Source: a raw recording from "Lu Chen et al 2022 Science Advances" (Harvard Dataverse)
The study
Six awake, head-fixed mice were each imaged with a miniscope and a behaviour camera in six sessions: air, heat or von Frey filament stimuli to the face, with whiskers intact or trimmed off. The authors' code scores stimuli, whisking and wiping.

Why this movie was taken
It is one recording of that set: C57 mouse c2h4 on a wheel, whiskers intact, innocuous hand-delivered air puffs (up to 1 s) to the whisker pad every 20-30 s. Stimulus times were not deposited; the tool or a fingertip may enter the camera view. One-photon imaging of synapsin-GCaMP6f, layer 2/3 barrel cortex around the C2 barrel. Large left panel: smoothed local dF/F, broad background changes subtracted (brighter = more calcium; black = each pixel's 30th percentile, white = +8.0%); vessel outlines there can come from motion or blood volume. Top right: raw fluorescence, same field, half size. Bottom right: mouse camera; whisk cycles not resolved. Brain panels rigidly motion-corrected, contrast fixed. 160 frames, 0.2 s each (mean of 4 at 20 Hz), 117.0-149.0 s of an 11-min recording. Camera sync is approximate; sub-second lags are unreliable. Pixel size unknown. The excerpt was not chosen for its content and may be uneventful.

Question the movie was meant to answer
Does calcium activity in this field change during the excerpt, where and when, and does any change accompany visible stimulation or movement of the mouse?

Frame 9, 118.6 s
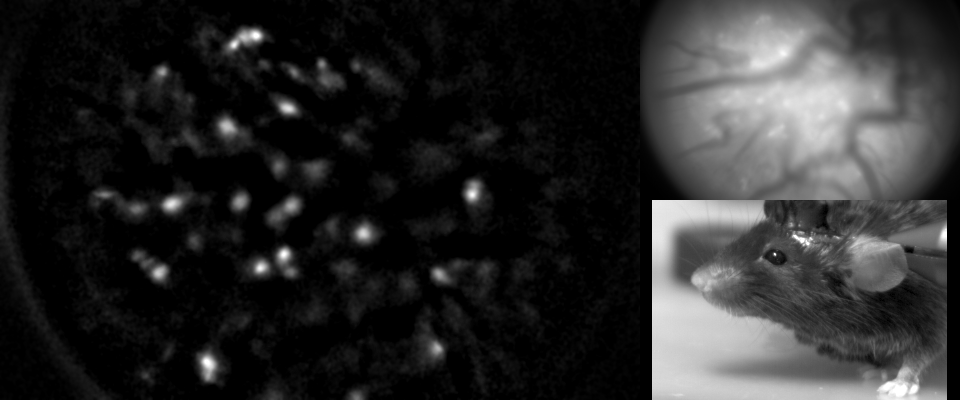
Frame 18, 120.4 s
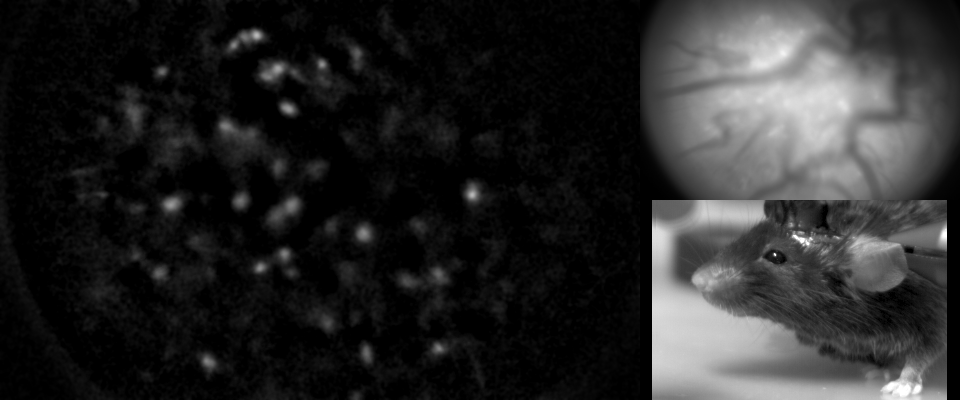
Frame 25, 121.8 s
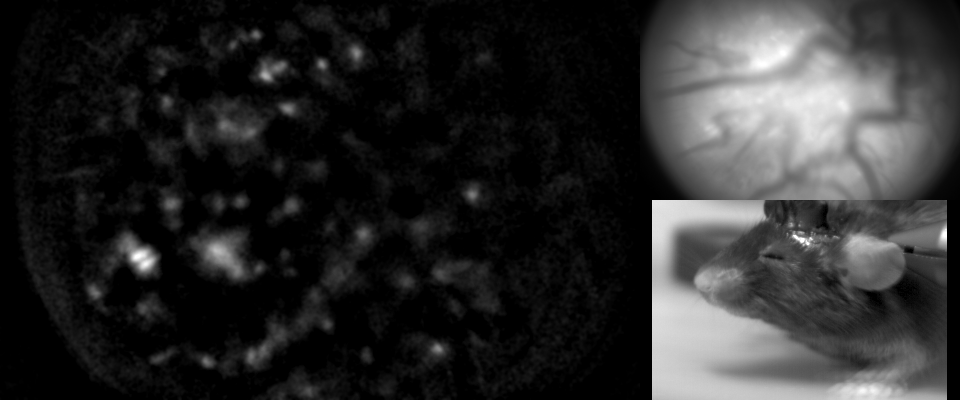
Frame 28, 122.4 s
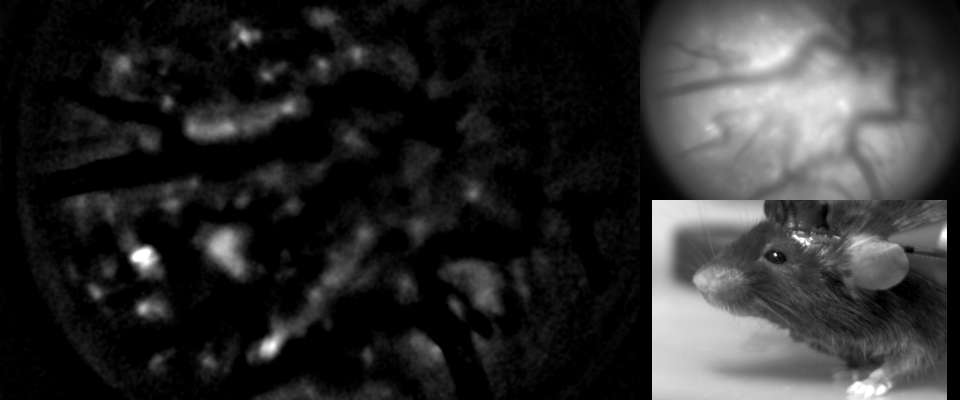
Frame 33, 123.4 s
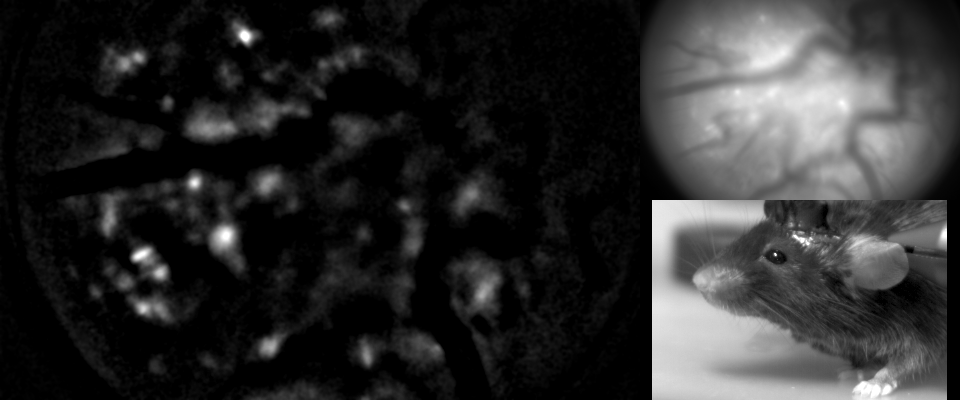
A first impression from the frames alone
Part of the 118 s movement-associated ensemble seems to return about 28 s later. Seen: two upper-edge sources, one central source and one lower-edge source bright at 117.8-118.8 s have close positional matches among the sources bright at 146.2-147.2 s. Both upper-edge sources look about the same size, and one keeps the same oblique elongation. The lower-edge match is less exact. Other 118 s members, such as the cell far toward the quiet side of the field, do not return. Both episodes accompany or follow small body movement with no tool visible. The notes treat these as separate ensembles. Inference: a partly fixed assembly may be re-engaged by movement or arousal. Positions were matched by eye, and many sources are active, so chance overlap must be tested.

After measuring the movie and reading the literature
Three cells light up together twice, probably by chance
Three brain cells that were bright together early in the clip were bright together again 28 seconds later, but that is about as much repetition as chance gives among so many busy cells, and most small movements of the mouse did not bring it back.

Does a group of barrel-cortex cells return, and does movement bring it back? The two tests that matter came out against the claim, with a limit. The window test cannot see very small groups: planted repeats of 3 cells were found in 3 of 40 runs, of 6 cells in 40 of 40. And the proposed test over 11 minutes cannot be run on a 32 s excerpt.

What is seen: three of the four named cells return at the same place within about 1 px, with the same shape, after some 20 s of quiet. The lower-edge match moves about 10 px and is probably a neighbour. The far-right cell does not return. Of the three, one was already fading at the first episode, so only one pair rises together both times, peaking at frames 9-10 and 148-149.

Is that more than chance? Nine of 166 sources are active in both windows, against 6.5 expected, p = 0.17; three of seven other thresholds give p of 0.014 to 0.03, uncorrected. Windows around the chosen times exceed their null (p = 0.015), but they were picked because they looked alike. Searching all tool-free window pairs gives p = 0.51. Counting distant pairs that peak together twice gives 12 against 9.6 by chance, p = 0.32, and the pair's correlation matches the best shuffled pair. The same measures do find recurrence in other movies: four of five overall, and two of five with the two strongest movement episodes left out. Recurring groups thus exist in this preparation, which is why I keep a small assembly at about 20%.

Movement: the pair rises together after 2 of 11 tool-free bouts, p = 0.24, and all three cells after 1 of 11. One member starts before the second bout. In the trimmed session of the same mouse the field registers well but these cells do not co-fire. Arousal was not measured.

Could processing make this? The rises are in raw fluorescence, and shift and sharpness do not follow them. Excerpting does matter: the first episode is cut at the start, and only two events fit. Averaging to 0.2 s hides the order of onsets.

Reading, inferred: coincidental overlap of active cells, about 70%. Recurring layer 2/3 ensembles are known from visual cortex (PMC8376248), and modulation of this layer by running and whisking is known (PMC6565743). Nothing new is established. The record is silent on it, and the paper was not found.

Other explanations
(1) A small real assembly or shared input re-engaged spontaneously: about 20%. For: one pair about 147 px apart with near-identical traces twice; local p = 0.015; recurrence in other mice; low power of the test for 2-4 cells. Against: pair count p = 0.32, look-elsewhere p = 0.51, two repeats only, no co-firing in the trimmed session (central cell at most 11 grey levels; a different focal plane there is not excluded).
(2) Movement or arousal brings them back: about 5%. For: rises begin near bouts 2 and 140. Against: 2 of 11 bouts, p = 0.24; no joint rise at the two larger puff movements; one cell falling at bout 2; (287,107) starts at about frame 135, before bout 140. Single cells did rise at some other bouts (lower at 81 and 109, first upper at 109), but not the group. Arousal was not measured (no pupil or wheel signal).
(3) Motion, focus or processing artefact: about 2%. Residual shift at most 0.18 half-size px; sharpness peaks at frames 30 and 132, not at these episodes; rises are in raw fluorescence.
(4) Puff-related late or preparatory activity: about 3%; one episode is 3 s before a puff, the other 4 s after.

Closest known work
PMC8376248 (opened, passages read): layer 2/3 ensembles in awake mouse visual cortex recur in spontaneous and evoked activity and over weeks, above shuffled data, with stable locomotion correlation. Same: layer 2/3, awake mouse on a treadmill, recurring co-activity. Differs: visual cortex, two-photon, long recordings. Left as new here: nothing established; only a pair or trio seen twice in barrel cortex.
PMC6565743 (opened, passages read): barrel-cortex layer 2/3 activity rises in running with whisking, fewer cells with whisking alone. Same area and layer; the passages read do not treat repetition of a particular small group.
PMC7043026 (abstract only; not opened): ensemble activity in mouse barrel cortex during spontaneous activity.

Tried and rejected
Rigid-shift null for positions (6 matches within 4 px against 0.45): shows that sources recur, not that a group does. Circular-shift null for the window overlap (null 7.5, p = 0.33): wrapping puts the windows only 18 frames apart and inflates it; replaced by identity and event-redraw nulls. First probe of the far cell used a wrong coordinate; repeated in a check. Not runnable here: CNMF-E on all 11 minutes (only 32 s available), and any test of arousal.

